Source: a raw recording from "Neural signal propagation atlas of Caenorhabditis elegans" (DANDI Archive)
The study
The authors activate single head neurons of C. elegans one at a time with light while imaging calcium across the head, to measure how activity passes between neurons and compare this with the anatomical wiring.

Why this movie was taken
It is one of many recordings made to build the atlas, not chosen for what it shows. The animal is an immobilized, awake young adult, strain AML462 (wild-type background), with nuclear GCaMP6s (brighter with more calcium) and the light-activated actuator GUR-3/PRDX-2 in its neurons. Left: fluorescence; small spots are neuronal nuclei. Right: change against the first 7 s, orange up, blue down, saturating at +/-100%, each frame averaged with the one before; movement gives paired orange and blue edges. Two-photon pulses are aimed at neuron ASER (7.4-7.9 s; 57% from left, 58% from top of each panel) and at an unidentified neuron (39.0-39.5 s; 71%, 32%). A ring marks the aim from 3 s before each pulse, red during it; a flash only during a pulse can be artefact. The clip is a 59 s excerpt at 2 volumes/s; each frame is a maximum projection of about 25 planes, so depth is lost. No motion or bleaching correction; scale not recorded; the view may be rotated or mirrored.

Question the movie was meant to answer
Does calcium change in the targeted neuron or in other neurons after each pulse, and if so where, when and in which direction?

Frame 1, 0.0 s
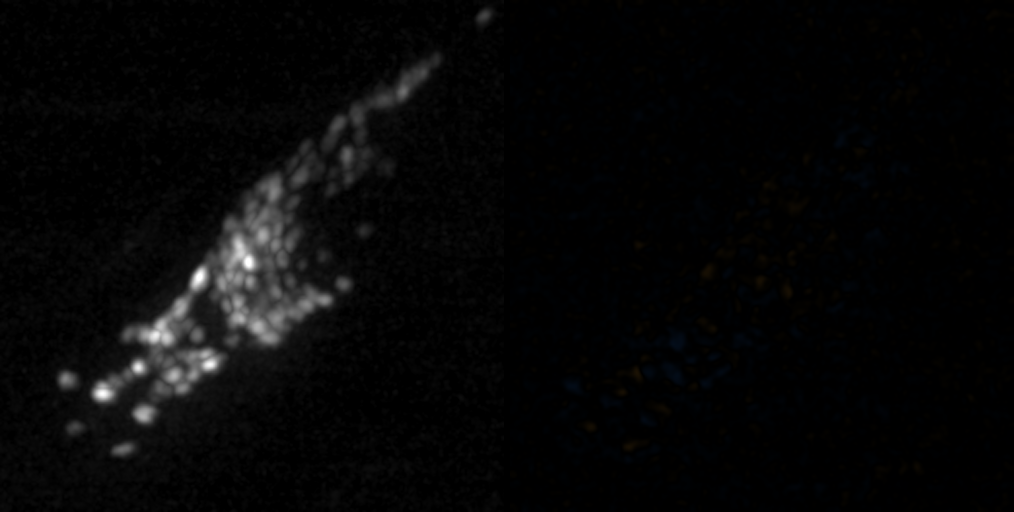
The worm's head ganglia hold most of the neurons of its brain, packed around the pharynx. Their neurites meet in the nerve ring, where synapses and gap junctions carry signals, while released neuropeptides can act more widely. Nuclear GCaMP6s shows each neuron as a separate spot and reports calcium as it spreads into the nucleus, so it follows activity with a lag and misses events confined to neurites. The dense cluster is ganglion cell bodies; the sparser strip between it and the group at one end may be where the nerve ring passes, and the thin file at the other end is probably the retrovesicular ganglion leading into the ventral cord.

The first target, ASER, is a glutamatergic salt-sensing neuron, known to be excited by falling salt and to synapse onto interneurons such as AIB, AIA and AIY. Light acting on GUR-3/PRDX-2 should depolarize it without any salt cue, testing what its output alone does in an intact network.

No pulse has been given, and the network is near its reference level, with only faint, scattered deviations in both directions that could be small spontaneous calcium fluctuations, slight movement or noise. Some nuclei are much brighter, but reporter expression and overlap in depth could explain that as well as calcium.

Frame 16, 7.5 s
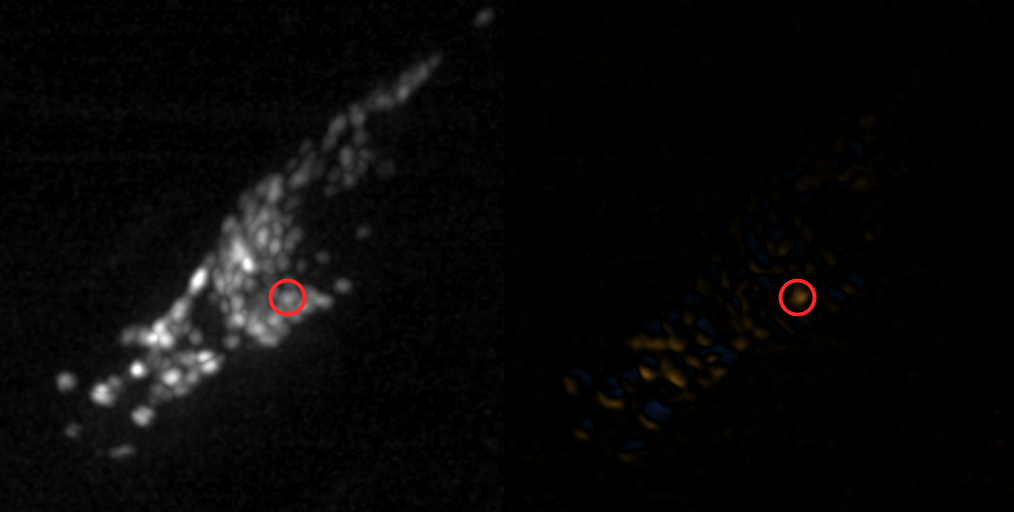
The pulse is now on ASER, and its nucleus shows a single compact rise with no matching fall beside it, where there was almost no change in the seconds before. Depolarization by GUR-3/PRDX-2 would let calcium into the cell, probably partly through voltage-gated channels. But the pulse light itself can give a flash, and calcium needs time to reach the nucleus, so only a rise that outlasts the pulse would show that ASER was activated.

No downstream response can be read yet. The stronger changes lie in the group at the presumed nose end, away from ASER, where rises sit against falls along the edges of many nuclei. Those nuclei have shifted slightly toward that end, and weaker changes of this kind were already there before the pulse. The head is therefore probably moving a little, perhaps from residual muscle or pharyngeal activity, although real calcium changes in some of these neurons could be hidden within it.

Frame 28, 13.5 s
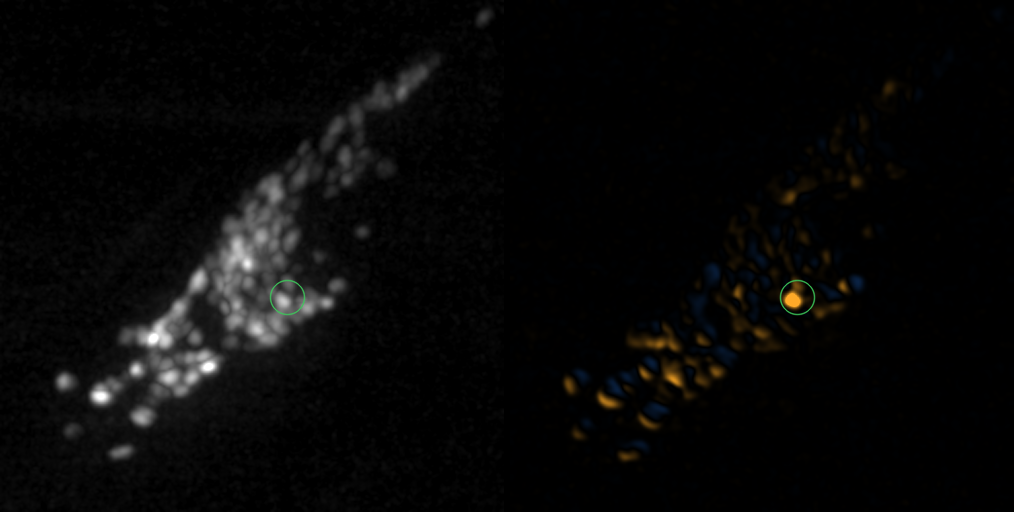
ASER has probably now been activated: a nucleus at the aim point shows a calcium rise that starts about 2 s after the pulse, reaches the top of the scale by 11–11.5 s and stands at about 3.5 times its starting fluorescence by 12–13.5 s. The glow during the pulse had mostly faded by 9 s, so it was probably mostly flash, and this later rise is the real response. Peroxide made by light is thought to oxidize PRDX-2, which then activates GUR-3-type receptors (PMC9521893), so slow build-up of that signal, gradual calcium entry and spread into the nucleus could explain the delay. The rise sits slightly off the flash, so a close neighbour, perhaps overlapping in depth, cannot be excluded.

Other cells are starting to change. One faint nucleus in the file toward the presumed ventral cord has roughly doubled by 13.5 s, only about 3 s behind ASER, and a nucleus just beside ASER rises by about half. The lead is short, so a relay from ASER and an independent event both fit. One elongated nucleus at the ganglion's edge, on the far side from ASER, begins to dim from about 12.5 s; inhibition or a small shift in depth could explain it. Paired edges are strengthening across the head, so movement probably explains many of the weaker changes.

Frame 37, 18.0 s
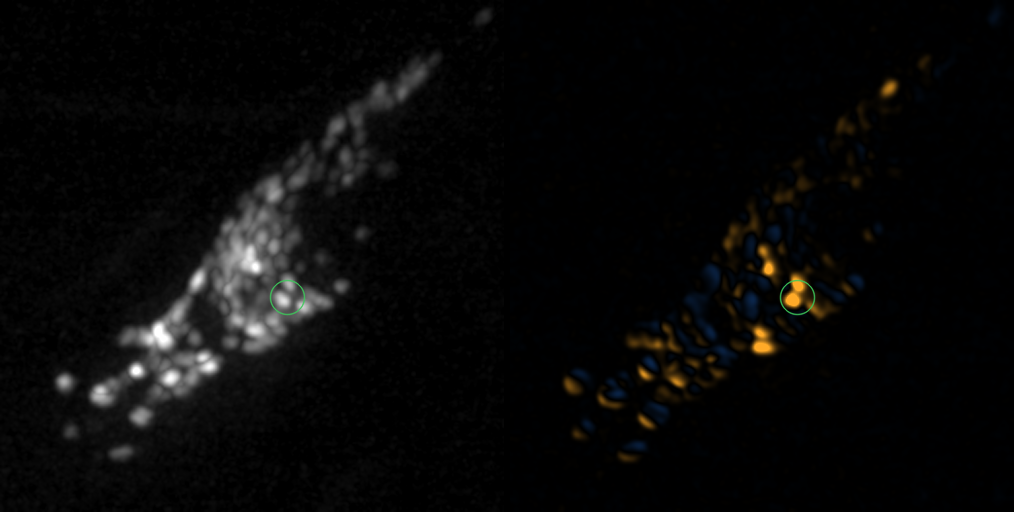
Activity now appears in several neurons beyond the target, as expected if ASER's output is spreading through the network, though one trial cannot prove that. The presumed ASER nucleus stays near the top of the scale, so its calcium remains high about 10 s after a half-second pulse. Rises build in an adjoining nucleus from about 12–13 s, in one or two deeper in the cluster from about 14–15 s, and in a pair at the ganglion's noseward edge mainly from 15 s. They are strong by 18.0 s without matching falls, unlike the largely unchanged paired edges near the nose. A nucleus on the cluster's far side begins to rise at about 17 s.

The nucleus in the file toward the ventral cord now stands at more than three times its starting signal, so this early rise was probably calcium rather than movement.

These staggered rises could reflect synaptic relays, slow peptide signalling or a spontaneous network transition. ASER's glutamate can excite or inhibit its partner AIB depending on salt experience (PMC9142520), so falls are as possible as rises. The adjoining cell might also have caught stray pulse light. The far-edge nucleus keeps dimming, and two nuclei inside the cluster begin to dim too, with inhibition or a depth shift still possible.

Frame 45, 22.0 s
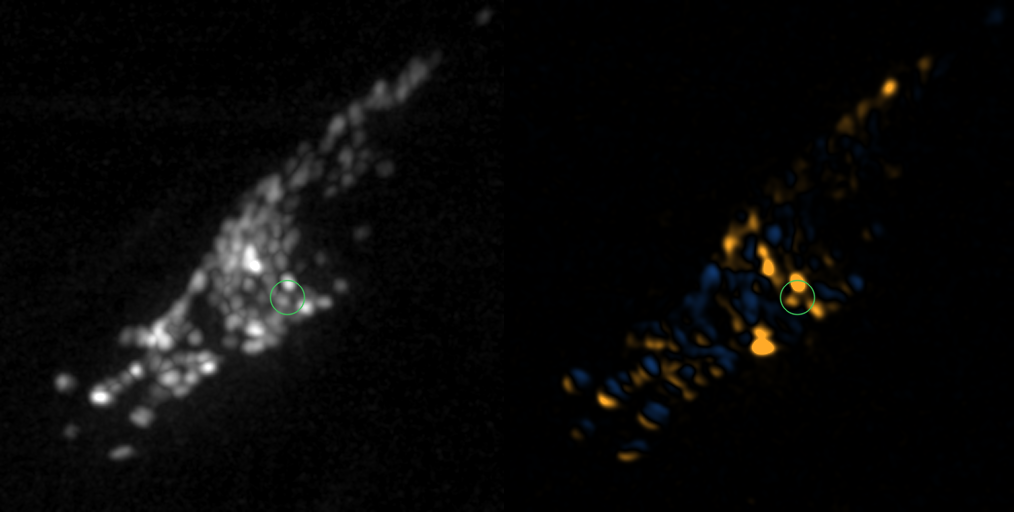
The presumed ASER is recovering while other neurons stay active. Its nuclear rise falls from the top of the scale after 18 s to about half its peak by 20 s and about 40% by 22 s, so the light-triggered drive has probably faded, letting pumps clear calcium. The adjoining nucleus stays near maximum throughout, so a shared shift or loss of focus is unlikely, and these are two separately behaving cells.

The pair at the ganglion's noseward edge and the deeper nuclei strengthen further, and rises that had already begun on the cluster's far side and just beside ASER grow. The active nucleus toward the ventral cord also brightens, with weaker rises in its neighbours. Activity outlasting ASER's own could reflect recurrent circuits, slow peptide signals or slow calcium clearance, but a spontaneous shift in network state fits too.

Other neurons are falling at the same time: the far-edge nucleus, two nuclei inside the cluster and an isolated nucleus beyond the ventral cord file have each lost roughly 40% of their starting signal. The isolated one has no bright neighbour to blur it. Opposed rises and falls suggest a coordinated change of state rather than simple spread of excitation, although depth shifts could contribute.

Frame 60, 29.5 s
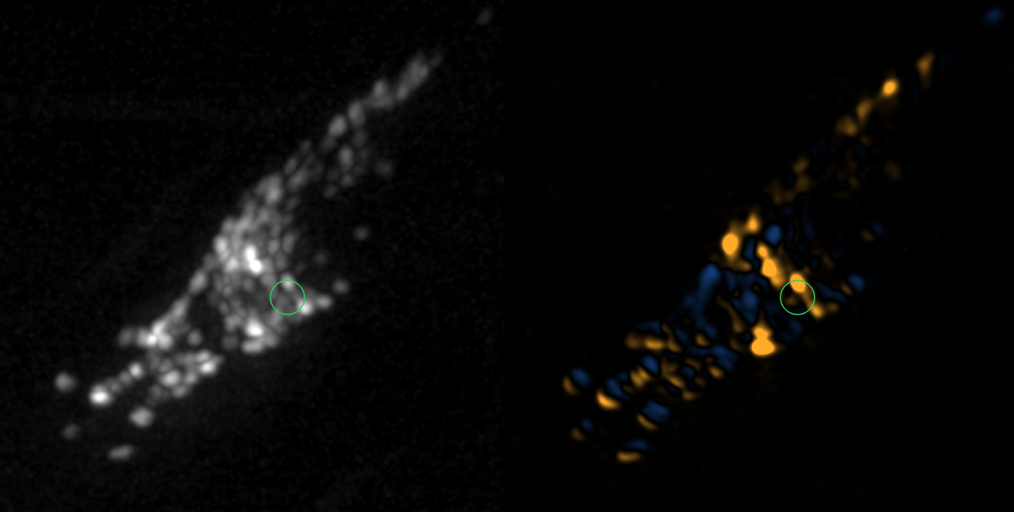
ASER has now nearly returned to its reference level while the activity beyond it persists, so the network no longer tracks the cell that was stimulated. ASER's nuclear rise levels off at about 22–24.5 s, then weakens to a trace by 29.5 s; this tail probably comes from slow calcium clearance. The adjoining nucleus is still high but dimmer in raw fluorescence, so it is probably declining too.

The noseward pair holds its rise, the far-side nucleus climbs to more than four times its starting signal, and the deeper active patch broadens. The active nucleus toward the ventral cord stays bright, with clearer rises in neighbours. Sustained states lasting tens of seconds occur spontaneously in immobilized worms, so recurrent circuits or slow peptide signals could maintain this one, whether or not ASER triggered it.

A second group of neurons keeps falling: the far-edge nucleus, two inside the cluster and the isolated one beyond the ventral cord file are all at about half their starting signal. In other whole-head recordings, AVA and RME neurons hold opposite states for long periods (PMC13661047), so a similar switch could be under way here, although these cells are not identified and slow depth drift remains possible. Paired edges near the nose remain mostly movement.

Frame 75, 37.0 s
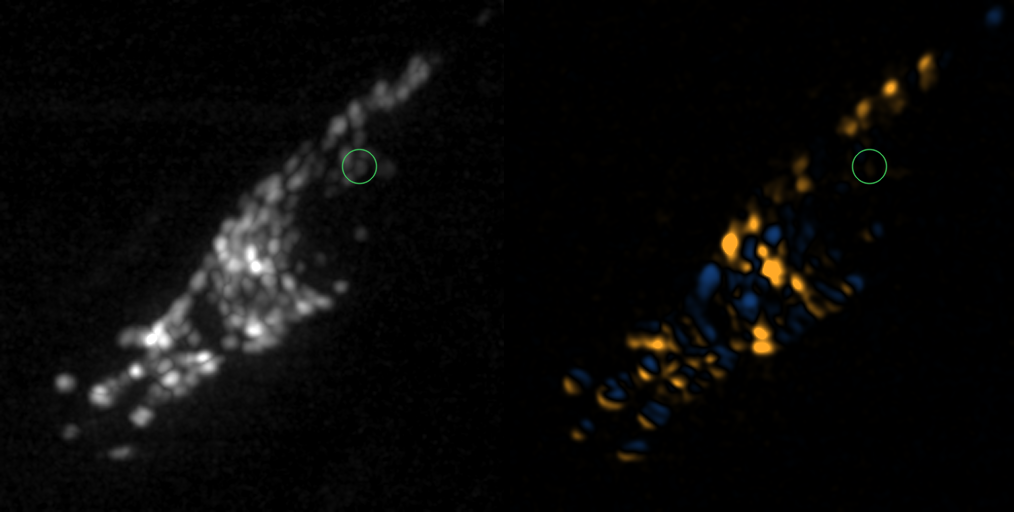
The active neurons are now separating in time, so their activity is not one uniform network state. The nucleus adjoining ASER declines to about half its peak rise by 37.0 s, and one of the pair at the ganglion's noseward edge also falls to about half, while its partner holds. The far-side nucleus and the deeper patch stay high. Each cell's own calcium entry and clearance, or its continuing synaptic or peptide input, probably sets how long its rise lasts. The nuclei dimming since ASER's pulse, at the far edge, inside the cluster and beyond the ventral cord file, are near their lowest, with inhibition, a change of network state or depth drift still possible.

New activity appears near the nose: between about 32 and 37 s one compact group of nuclei there brightens in place, with little shift, so part of its change is probably calcium. It comes 25 s after ASER's pulse and before the second one, so it is probably spontaneous or a late network effect.

Toward the ventral cord, rises remain strong and some are still growing, and two nuclei just beyond the main cluster become clearer.

The second target, a faint nucleus beside the presumed ventral cord file, is now marked but not yet stimulated. It lies near its reference level, but the network around it is not at rest, so later changes must be judged against these ongoing trends.

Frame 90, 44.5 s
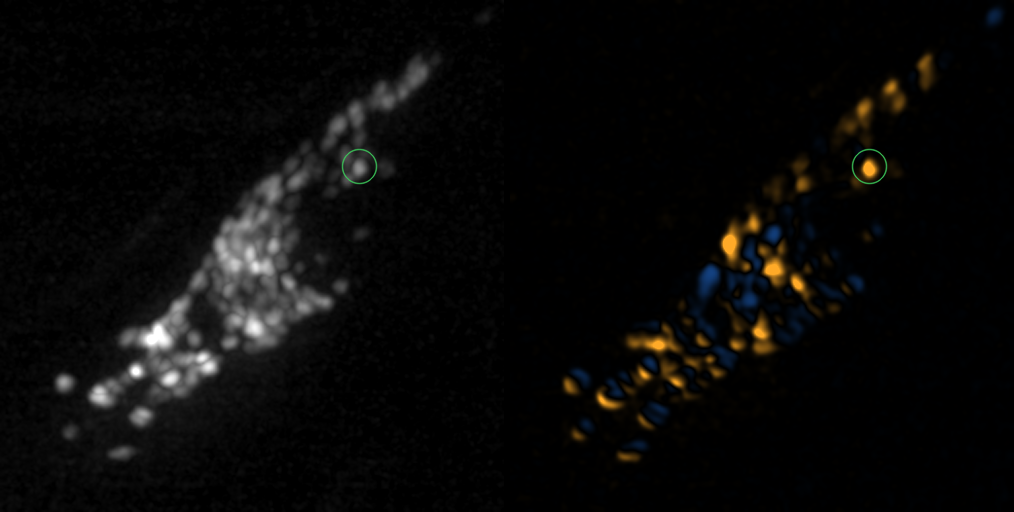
The second target neuron has now been activated: its nucleus shows a strong calcium rise that outlasts the pulse by seconds. Only a faint, diffuse glow appears nearby during the pulse, and it is gone by 41.0 s, so that was probably flash. The target is still near reference then, begins to rise at about 42–43 s and tops the scale by 44.5 s. Raw fluorescence brightens in place with no matching fall, which argues against movement. The lag of about 3 s is slightly longer than ASER's, as expected if slow GUR-3/PRDX-2 signalling and calcium spread into the nucleus set the delay in both cells.

No clear response beyond the target can be assigned yet. Very faint rises beside it could be neighbours or blur from the bright nucleus. One nucleus in the group between the nose and the main cluster brightens by about a third by 44 s, but it had begun to creep up before the pulse. The nose group that brightened before the pulse simply stays high. The noseward pair and deeper patch shrink, and one of the pair was already declining before the pulse, so this is probably continued recovery rather than inhibition. The far-side nucleus is only starting to decline, and the dimmed nuclei stay low, so those slower states persist through the second stimulation.

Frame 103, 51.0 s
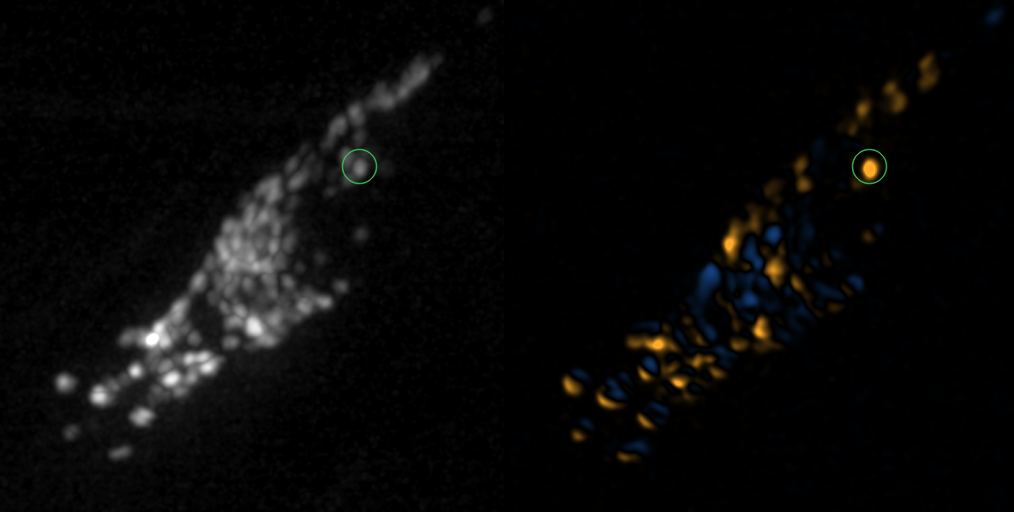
The second target stays strongly active about 11 s after its half-second pulse, while much of the earlier network activity winds down. Its nuclear rise peaks at about 47 s and is only about a tenth lower by 51.0 s, so calcium entry or slow clearance outlasts the light.

The far-side nucleus has lost about half its peak rise, as have the deeper patch and the most active nucleus toward the ventral cord, and the nucleus adjoining ASER keeps falling. One of the noseward pair is almost back to reference while the other still holds about half its rise. Calcium clearance as earlier drive fades probably explains this, and inhibition by the second target cannot be excluded. Within the deeper patch, the nucleus that was brightest at the start has sunk to about half its starting signal, a fall that began before this pulse.

Two other nuclei rise instead. One in the group between the nose and the main cluster is up by about half, and an isolated one near the nose by about a quarter after starting at about 45 s. They could be slow responses to the second target, but the first was already creeping up before the pulse, so spontaneous activity fits as well. The isolated dim nucleus beyond the ventral cord file is starting to recover, whereas the far-edge nucleus remains low.

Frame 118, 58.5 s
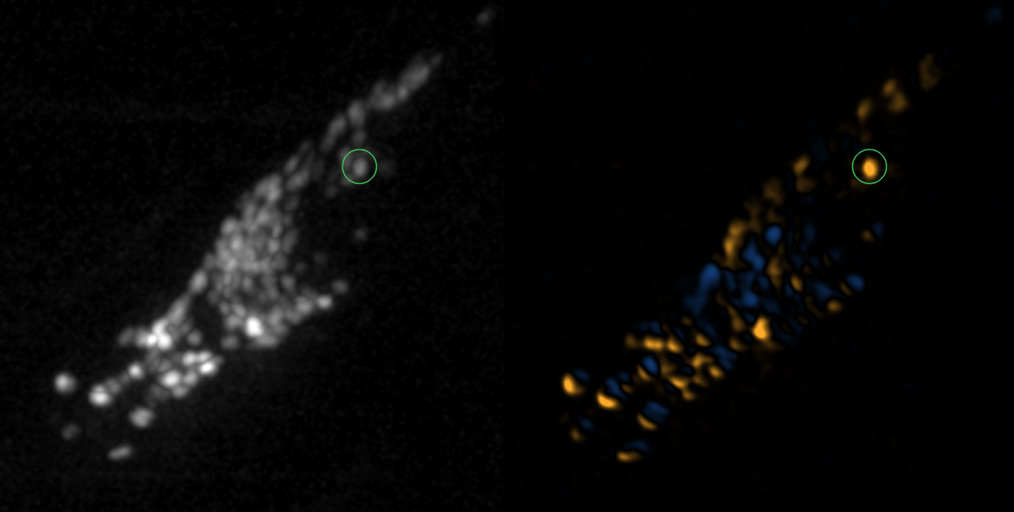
The second target is still active about 19 s after its half-second pulse, with roughly three quarters of its peak rise left at 58.5 s, whereas ASER kept only about a quarter at the same delay. Stronger or longer GUR-3/PRDX-2 drive, slower calcium clearance or intrinsic sustained activity could explain the difference; the target's low resting brightness inflates its relative change but not the fraction retained.

Outside the target, the earlier activity mostly fades. The far-side nucleus and deeper patch shrink further, and the rises toward the ventral cord weaken, as expected if calcium is cleared while drive falls. One nucleus at the ganglion's noseward edge instead holds its rise, so decay is not uniform. The isolated nucleus beyond the ventral cord file has regained about half of what it lost, while the far-edge nucleus remains low.

Near the nose, many changes are still paired edges from movement, but two nuclei keep brightening in place: one between the nose and the main cluster reaches about 1.8 times its starting signal, and an isolated one near the nose about 1.5–1.6 times. The nose group that brightened at 32–37 s is now declining.

Both targets were therefore probably activated. Delayed rises and falls followed ASER stimulation, and two slow anterior rises overlapped the second response, but one trial cannot establish causation in either case.

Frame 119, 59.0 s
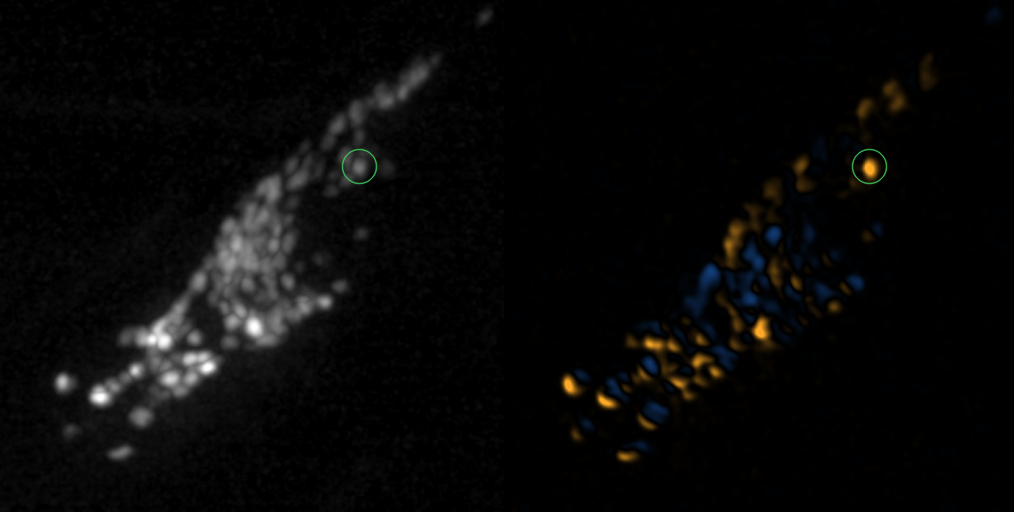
The network does not visibly change in this last half second. The second target's nucleus still holds a strong calcium rise about 19.5 s after its pulse, the noseward-edge nucleus stays high, the modest rises toward the presumed ventral cord persist, and the far-edge nucleus remains low. The slight differences near the nose are no larger than the usual flicker, and there the rises still sit against falls, as expected from small movements.

This stability fits nuclear calcium that changes over seconds, although averaging with the previous frame would also soften any abrupt change. The clip therefore ends before the second target recovers, leaving the full length of its response unknown. It also leaves open whether the lasting rises elsewhere were driven by ASER or arose spontaneously; repeated stimulation of ASER, compared with unstimulated periods, would be needed to tell.

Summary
In the worm's head ganglia, neurons signal through synapses, gap junctions and neuropeptides, and nuclear GCaMP6s reports their calcium with a lag. The network began near its reference level. ASER's pulse (7.4-7.9 s) gave a glow, probably mostly flash, that had largely faded by 9 s. The presumed ASER nucleus then rose from about 10 s, topped the scale by 11-11.5 s, fell to about half its peak by 20 s and was only a trace by 29.5 s. One neuron toward the ventral cord and the nucleus adjoining ASER rose from about 12-13 s, the deeper cluster and a noseward-edge pair from 14-16 s, and a far-side nucleus from about 17 s. Most of this outlasted ASER's response and faded at different rates, mainly after 37 s. Meanwhile at least four nuclei, at the far edge, inside the cluster and beyond the ventral cord file, dimmed by half or more, from about 12-18 s to a low near 40 s. A group near the nose brightened at 32-37 s. The second target, pulsed at 39.0-39.5 s, rose from 42-43 s, peaked near 47 s and stayed high to 59.0 s. Small head movements explain most paired changes near the nose.

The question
Partly answered. Calcium probably rose in both targeted neurons, about 2 s after the pulse in ASER and 3 s in the second target, well beyond the flash (ASER at 11-18 s, the second target at 44.5-59.0 s). ASER's identity is slightly uncertain because its rise sits just off the flash. After ASER's pulse, other neurons rose at 12-30 s near ASER, at the ganglion's noseward edge, in the deeper cluster, on its far side and toward the ventral cord, and several fell over the same period. A single trial cannot separate propagation from spontaneous activity or, for the adjoining cell, stray light. After the second pulse, two nuclei toward the nose brightened slowly, from about 41 and 45 s, to roughly 1.5-1.8 times their starting signal; one was already creeping up, so neither can be assigned to the pulse, and ongoing decay could have masked weaker responses.

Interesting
First, the two targets began to rise after similar delays, but 19 s after its pulse ASER kept about a quarter of its peak rise and the second target about three quarters. The difference in decay is clear for this trial; its cause is not. It could reflect GUR-3/PRDX-2 level, calcium clearance or intrinsic sustained activity. Repeated pulses at several doses, with cytoplasmic GCaMP or voltage imaging, would help to tell.

Second, the rises beyond ASER were staggered and outlasted its own. I am fairly sure of the timing, but not that ASER caused it: the ventral cord neuron lagged ASER by only about 3 s. Recurrent circuits, peptides or a spontaneous state could sustain them. Randomized real and sham pulses, then unc-31 mutants (impaired dense-core vesicle release) and unc-13 mutants (impaired synaptic release), would separate these.

Third, several nuclei dimmed while others rose, and the isolated one beyond the ventral cord file recovered partly as the rises faded. This fits two opposed groups, as known for AVA and RME (PMC13661047), more than bleaching, which would not recover. My confidence is moderate because depth drift could contribute and the cells are unidentified. A calcium-insensitive nuclear marker, tracked in full volumes over repeated trials, would test this.

